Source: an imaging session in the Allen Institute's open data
# Layer 5 cells that favour faint gratings, and cells that fire when fast ones stop

One pyramidal neuron in this mouse's primary visual cortex answered a drifting grating vigorously at 20% contrast. When the same grating appeared at 80%, the neuron did nothing. It had plenty of company. Nearly half of the tuned cells in this patch of layer 5 responded best at 20% contrast or less, and the population as a whole was most active at 20%. That is unexpected, because an earlier survey of the same mouse line found that layer 5 cells prefer high contrast almost exclusively (Millman et al., 2020, eLife).

Fast motion brought a second surprise. The population's response to it built up over a second or more, and a fifth of the cells fired once it had ended. All the measurements below come from one hour in one mouse. Findings from other work are named as such, and the mechanisms are proposals.

## The cells and the experiment

Layer 5 is a main output layer of the cortex. Its pyramidal neurons send axons to other cortical areas and to the striatum, thalamus and midbrain, and each extends a long apical dendrite, the trunk, towards the brain surface. In this three-month-old male, the Rbp4-Cre line placed the calcium indicator GCaMP6f in a mixture of these neurons.

Eight stacked planes, 400 µm wide and 231 to 392 µm deep, were each imaged 9.5 times a second. Many neurons appeared in several planes, as a cell body below and a trunk above. The 194 clearly active outlines belonged to about 101 neurons, each counted once here. Of these, 85 were cell bodies at 304 µm or deeper. That is shallow for layer 5, so the label rests mainly on the mouse line.

The mouse, head-fixed on a running disc, had no task. It watched 1,093 gratings drifting in eight directions, each shown for 2 s and followed by 1 s of grey. One kind of block varied contrast from 5 to 80% at a drift rate of one cycle per second (1 Hz). The other varied drift rate from 1 to 15 Hz at 80% contrast. Both were shown twice, with six minutes of grey at half time. Stimulus times agreed with a light sensor on the screen to about one video frame. The mouse ran on 92% of trials in the first half and 50% in the second.

Activity is given relative to grey screen, in standard deviations (SD) of each cell's own signal. Population averages are small because a typical cell answers only one or two directions.

## Different cells take different contrasts

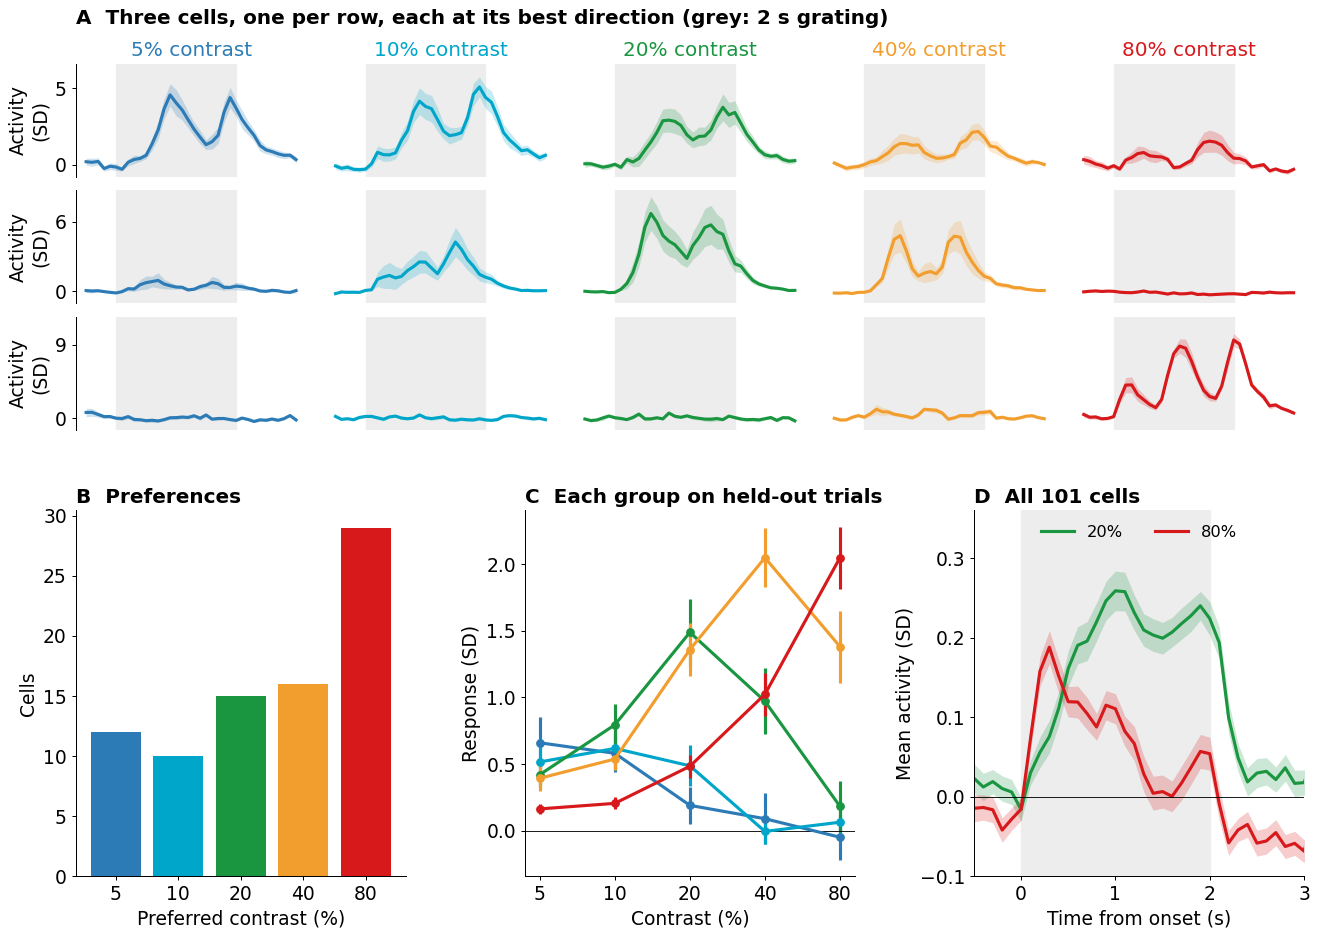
Of the 101 neurons, 82 distinguished reliably among the gratings of the contrast blocks. Twelve responded best at 5% contrast, 10 at 10%, 15 at 20%, 16 at 40% and 29 at 80% (panels A and B). The highest contrast was therefore the commonest single preference, yet 37 cells, or 45%, peaked at 20% or below. These preferences held on trials that played no part in choosing them (panel C), although the 5 and 10% groups were nearly alike and responded only a third as strongly as the 80% group. On such trials, 40 of the 82 cells gave less than half their best response at 80%.

The whole population peaked in the middle of the range. Its mean response across the five contrasts was 0.12, 0.14, 0.20, 0.16 and 0.08 SD. The peak at 20% appeared in both blocks, with the mouse running or still, and with or without subtracting the glow of surrounding tissue. Less total activity did not mean less information. In a fresh block, the population pattern identified the direction of an 80% grating on 81–91% of trials and of a 5% grating on roughly 30–60%, against a chance level of 12.5%.

Two results temper this. Firing inferred from the calcium signal declined more gently: the response at 80% was 62% of the peak, compared with 40% for calcium itself, and it slightly exceeded the response at 5%. Also, among 36 weakly active but tuned outlines left out of the count, only four preferred 5 or 10%. A sample of clearly active cells may thus overstate the faintest preferences.

Depth does not explain the disagreement with the earlier survey, which imaged at 375 µm. In the two deepest planes here, 11 of 19 tuned cells preferred 20% or less. This mouse's frequent running, the local mixture of cell types or different criteria could all contribute.

The same survey suggests a mechanism. It found that somatostatin interneurons, which inhibit pyramidal cells, respond at high contrast. VIP interneurons, which inhibit the somatostatin cells, respond at low contrast. A pyramidal cell whose excitation saturates early would then lose ground as contrast recruits more inhibition. If that crossover differs from cell to cell, each will have its own best contrast. No interneurons were recorded here, so this remains an inference.

## A strong grating leads for less than half a second

The population began by treating contrast in the textbook way (panel D above). At 0.3 s after onset, an 80% grating had raised activity to 0.19 SD and a 20% grating to only 0.08. The curves crossed between 0.4 and 0.5 s. In the final half second the strong grating sustained just 0.03 SD, while the weaker one sustained 0.22.

Cells preferring 80% reached half their response in about 0.15 s and stayed active throughout. Cells preferring 5 or 10% needed about 0.45 s to reach half their response to a 5% grating. The lag may belong to the stimulus more than the cell, since the first group was just as slow at 20%.

Strong gratings pushed the cells preferring 5 or 10% below their resting level. On separate trials from the drift-rate blocks, a slow 80% grating did so in 18 of the 22, and it roughly halved their inferred firing compared with grey. The mouse was evidently still seeing the stimulus, since the cells that preferred 80% responded well on those same trials.

The suppressed cells had no opening burst to tire from, so inhibition following the fast excitation of their neighbours fits better than fatigue. They supplied only about a quarter of the population's decline, however, and adaptation may contribute to the rest. Some suppression could also be inherited, as cells that contrast silences are known in the mouse retina and thalamus (Jacoby and Schwartz, 2018, Frontiers in Cellular Neuroscience).

## The response to fast motion builds slowly

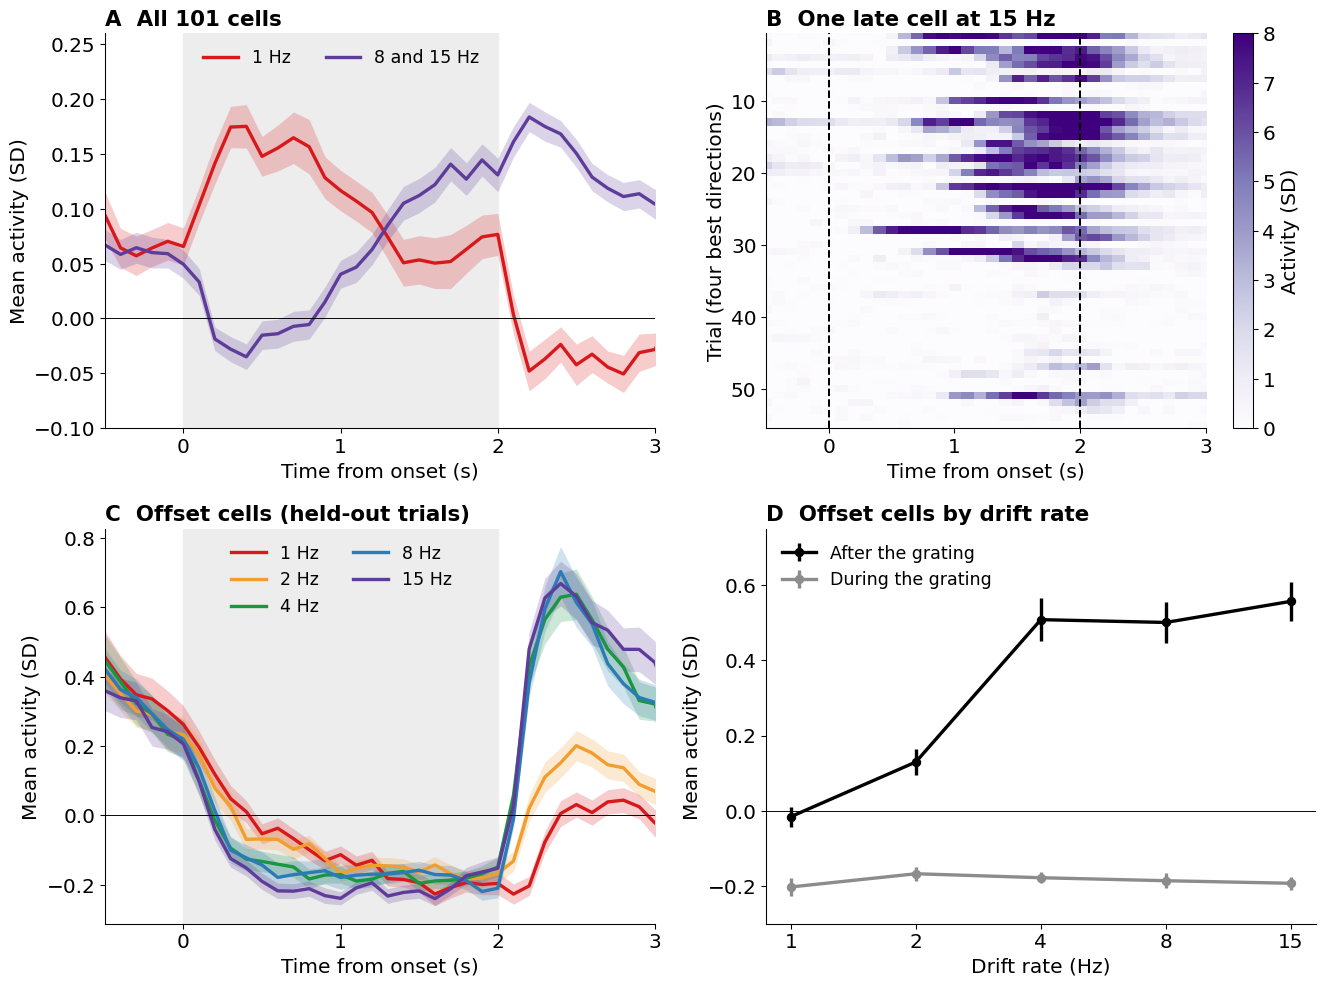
Most cells liked slow drift. Of 68 that distinguished among the gratings of the drift-rate blocks, 50 preferred 1 or 2 Hz and 15 preferred 8 or 15 Hz. Fast drift, however, reversed the time course of the whole population (panel A, where activity lingering from the previous grating lifts the start of both curves). Under a 1 Hz grating, activity was 0.16 SD between 0.2 and 0.7 s and faded to 0.06 by the last half second. At 8 and 15 Hz it was −0.02 SD early on and then climbed to 0.13. That quiet start hid about a dozen cells that were already excited while others were suppressed.

Twenty-five cells showed the climb individually, compared with at most 12 under slow gratings. As a group they began rising within 0.3 s, but the median cell took about a second to reach half its response. Cells picked in one block were still slow in the other, at 0.8 to 1.1 s. The sluggish calcium signal explains only part of this. Inferred firing reached halfway at about 0.7 s, against 0.1 s in cells answering strong, slow gratings.

On single trials a late cell could stay silent for a second and then switch on abruptly (panel B). The cell shown responded much less in the second block, when the mouse rested more. Across the population the climb survived at rest, but it ended at 0.04 SD compared with 0.16 during running.

One guess is that the early visual pathway adapts to rapid flicker, so that a strong, fast grating gradually comes to act like a faint one and inhibition relaxes. The evidence is mixed. Among cells tuned in both kinds of block, 10 of 22 that preferred 20% contrast or less also preferred 8 or 15 Hz, against 3 of 28 that preferred 80%. Some of that link is expected, because slow strong gratings suppress the first group. Moreover, the population pattern under fast gratings resembled the pattern under faint ones only weakly, with correlations of 0.2 to 0.3. It resembled the pattern under strong slow ones slightly more, at about 0.4. Some cells treat fast and faint alike, but the population does not.

## A fifth of the cells fire when fast motion ends

Twenty-one neurons became active when a grating of 4 Hz or faster gave way to grey. Seventeen of them had been below their resting level while it was on. They did more than recover, for 18 rose above the level they kept during the six minutes of grey. Their signal was fading but still raised when the next grating arrived, which is why the traces in panel C start high. Many also favoured faint gratings: of those tuned in the contrast blocks, two thirds preferred 20% or less.

Their response depended on whether the vanished stimulus had been fast. On held-out trials it was −0.02 SD after 1 Hz, 0.13 after 2 Hz, and 0.50 to 0.56 after 4, 8 and 15 Hz (panel D). Taking each rate separately, one cell had a reliable offset response after 1 Hz and 18 had one after 15 Hz. Direction mattered much less, with a clear effect in only three of the 21. This argues against a direction-specific motion aftereffect. The response occurred both during running (0.50 SD) and at rest (0.36).

The cells came on in a loose sequence. They reached half their response between 0.05 and 0.52 s after the grating ended, and their order was moderately repeatable between blocks, with a rank correlation of 0.49. Eleven peaked within half a second, and the other ten peaked at 0.7 s or later.

Rebound from inhibition is the obvious candidate. Pyramidal cells in the visual cortex of anaesthetised mice can fire rebound spikes when artificial activation of interneurons stops (Shapiro et al., 2025, Journal of Physiology). Yet the dip during the grating was almost identical at every drift rate, between −0.17 and −0.20 SD, while the aftermath differed greatly. The visible suppression therefore does not predict the rebound. Calcium cannot show how far below threshold a silent cell is held, so fast gratings may impose deeper, hidden inhibition. Alternatively, the offset signal may arrive ready-made from the thalamus.

## Preferences and firing order last the hour

The two contrast blocks began 34 minutes apart. Between them, 85% of tuned cells kept their best contrast to within one step, where chance would give 55%. Likewise 71% kept their best axis of motion, where chance would give 25%. Random halves of the trials, which ignore time, agreed no better, at 87% and 72%. Most apparent changes of preference were thus trial-to-trial noise. Full tuning profiles did change a little, correlating at a median of 0.64 across blocks and 0.72 across random halves. The drop in running may explain that difference.

Timing was stable too. Of 46 cells well driven by a strong 1 Hz grating, 31 pulsed in step with the passing bars, as the example cells in the first figure do. Different cells peaked at points spread around the one-second cycle. The median cell shifted its place by only 68 ms between the two halves of the session. The likely cause is geometric: each cell fires when a bar crosses its own receptive field, so the sequence needs no chain of connections among the cells.

Block changes left little trace. The 80%, 1 Hz grating occurred both among fainter gratings and among faster ones, and 54 responsive cells gave it the same mean response, 1.9 SD, in both settings. Responses over the first ten trials of each block were within the ordinary range. For this one shared grating at least, the cells adjusted little to recent stimulus statistics.

## Setting off excites deep cells more than running does

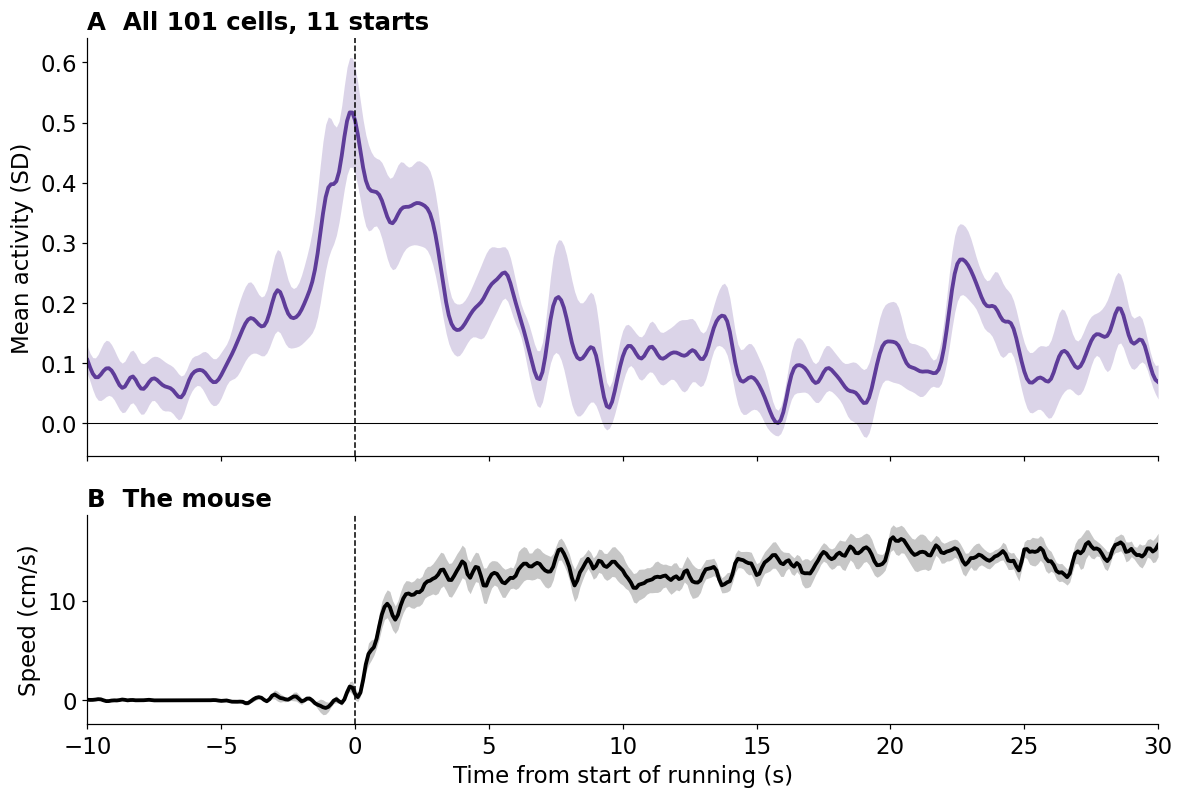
The mouse started a sustained run from rest 11 times. From 1 s before to 3 s after each start, population activity averaged 0.39 SD, twice the mean response to the most effective contrast. It had been 0.07 at rest, and it fell back to 0.12 while the mouse carried on at 14 cm/s. The surge exceeded the later running level at all 11 starts, including one on a grey screen. None of 5,000 time-shifted comparisons matched it.

Twenty-three cells took part reliably. They included 22 of the 74 cells at 325 µm or deeper but only one of the 27 above. Their bodies were also slightly wider, about 19 µm against 16.5 µm. Nearly silent outlines barely changed, which argues against simple movement of the image. The surge began before forward running, but so did small movements of the wheel, so it cannot be called a prediction of movement.

Arousal or movement-related input to large, deep pyramidal cells is a plausible source. These might be the neurons that project to the midbrain, although size and depth are weak evidence of identity.

Steady running had the familiar effect. Within the second-half blocks, it multiplied responses to preferred gratings by 2.6 in the contrast block and 1.9 in the drift-rate block. Such gain is well known in the upper layers, where simple release from inhibition does not fully explain it (Pakan et al., 2016, eLife). The gratings in turn affected the running mouse, which sped up by 2.6 cm/s for strong slow ones in the contrast blocks and slowed by 2.2 cm/s for the fastest. These changes cannot have produced the contrast peak, the late climb or the offset response, since all three persisted at rest.

## The apical trunk carries the cell body's message

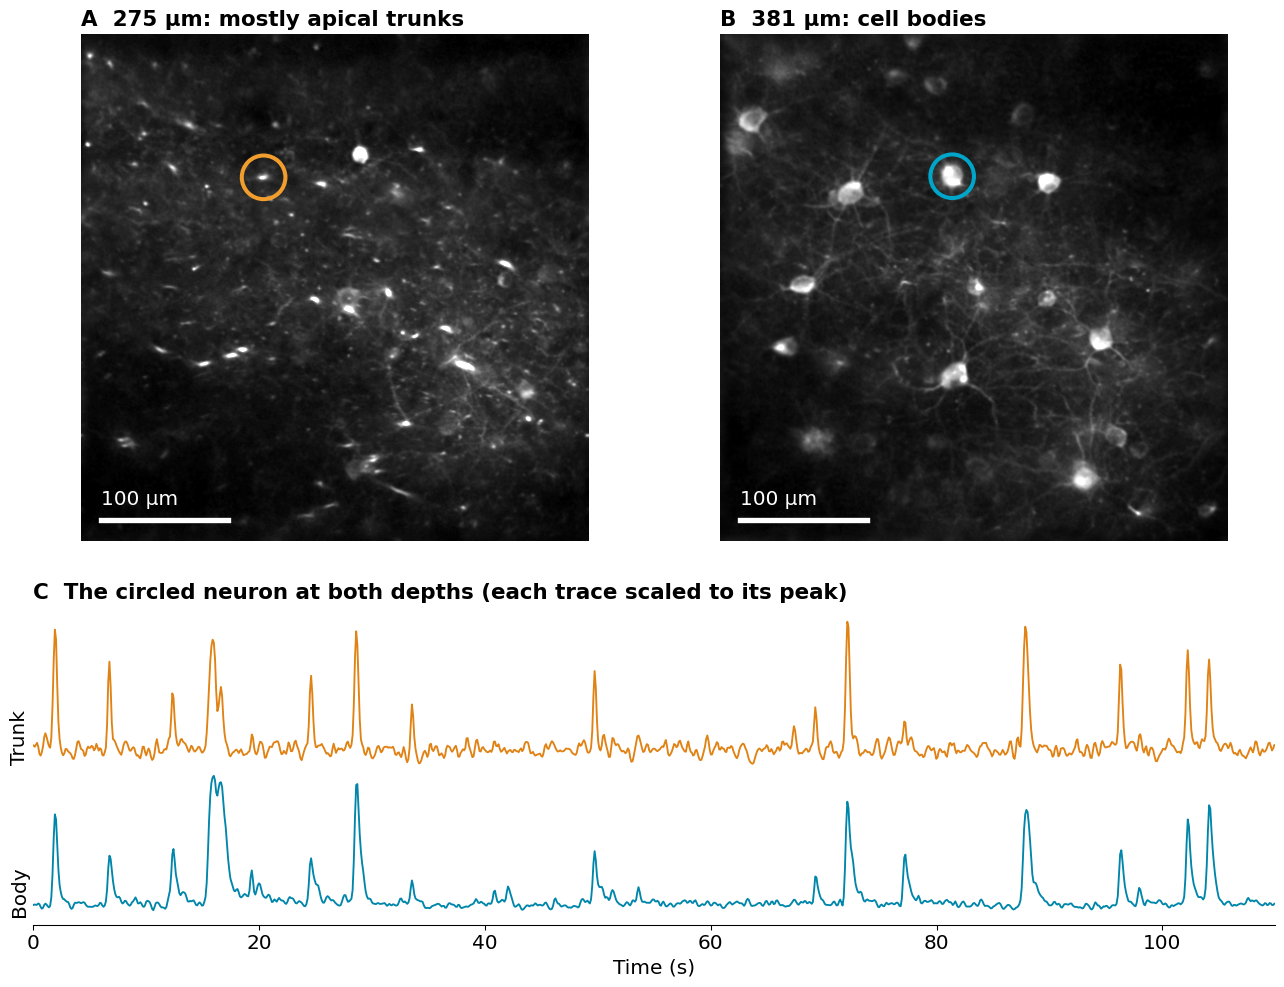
Twenty-three cell bodies could be paired with a trunk 50 to 119 µm above them. Of 2,096 clear calcium events in those trunks, 95% coincided with activity in the cell body, against 21% by chance. One or two outlines, which may have contained a second dendrite, supplied most of the exceptions. Agreement was as high for planes scanned at different instants, so leakage between simultaneously scanned planes does not explain it.

The reverse relation was weaker. In the median pair, the trunk registered 94% of the largest quarter of cell-body events but only 33% of the smallest quarter. Running made no difference to the coupling, with correlations of 0.61 during running and 0.60 at rest. In 14 of 17 tuned pairs, trunk and cell body preferred the same contrast.

This agrees with earlier imaging of layer 5 cells in visual cortex, which found strong, asymmetric coupling that locomotion did not alter (Francioni et al., 2019, eLife). The probable mechanism is that spikes travel backwards up the trunk, with bursts admitting much more calcium than isolated spikes. Two cautions apply here. The trunks were dimmer, so noise will have hidden some small events. The pairs were also recognised partly by their shared activity, so a wholly independent trunk would have been missed. The distant tufts, where independent events are more likely, lay above the imaged volume.

## What this patch of cortex sends onward

A target of these neurons would learn little about stimulus strength by adding up their activity. It would need to know which cells were active and when. One group promptly reports strong, slow gratings, and others report faint ones more slowly. Fast motion recruits cells gradually, and its end recruits a largely different set.

Whether other mice share this arrangement is open, and without measurements of the pupil or gaze, arousal and eye movements remain possible contributors to the slow responses. The inhibitory account does make a clear prediction. Silencing somatostatin interneurons should let the faint-preferring cells respond at 80% contrast and should lessen the population's decline after the first half second.

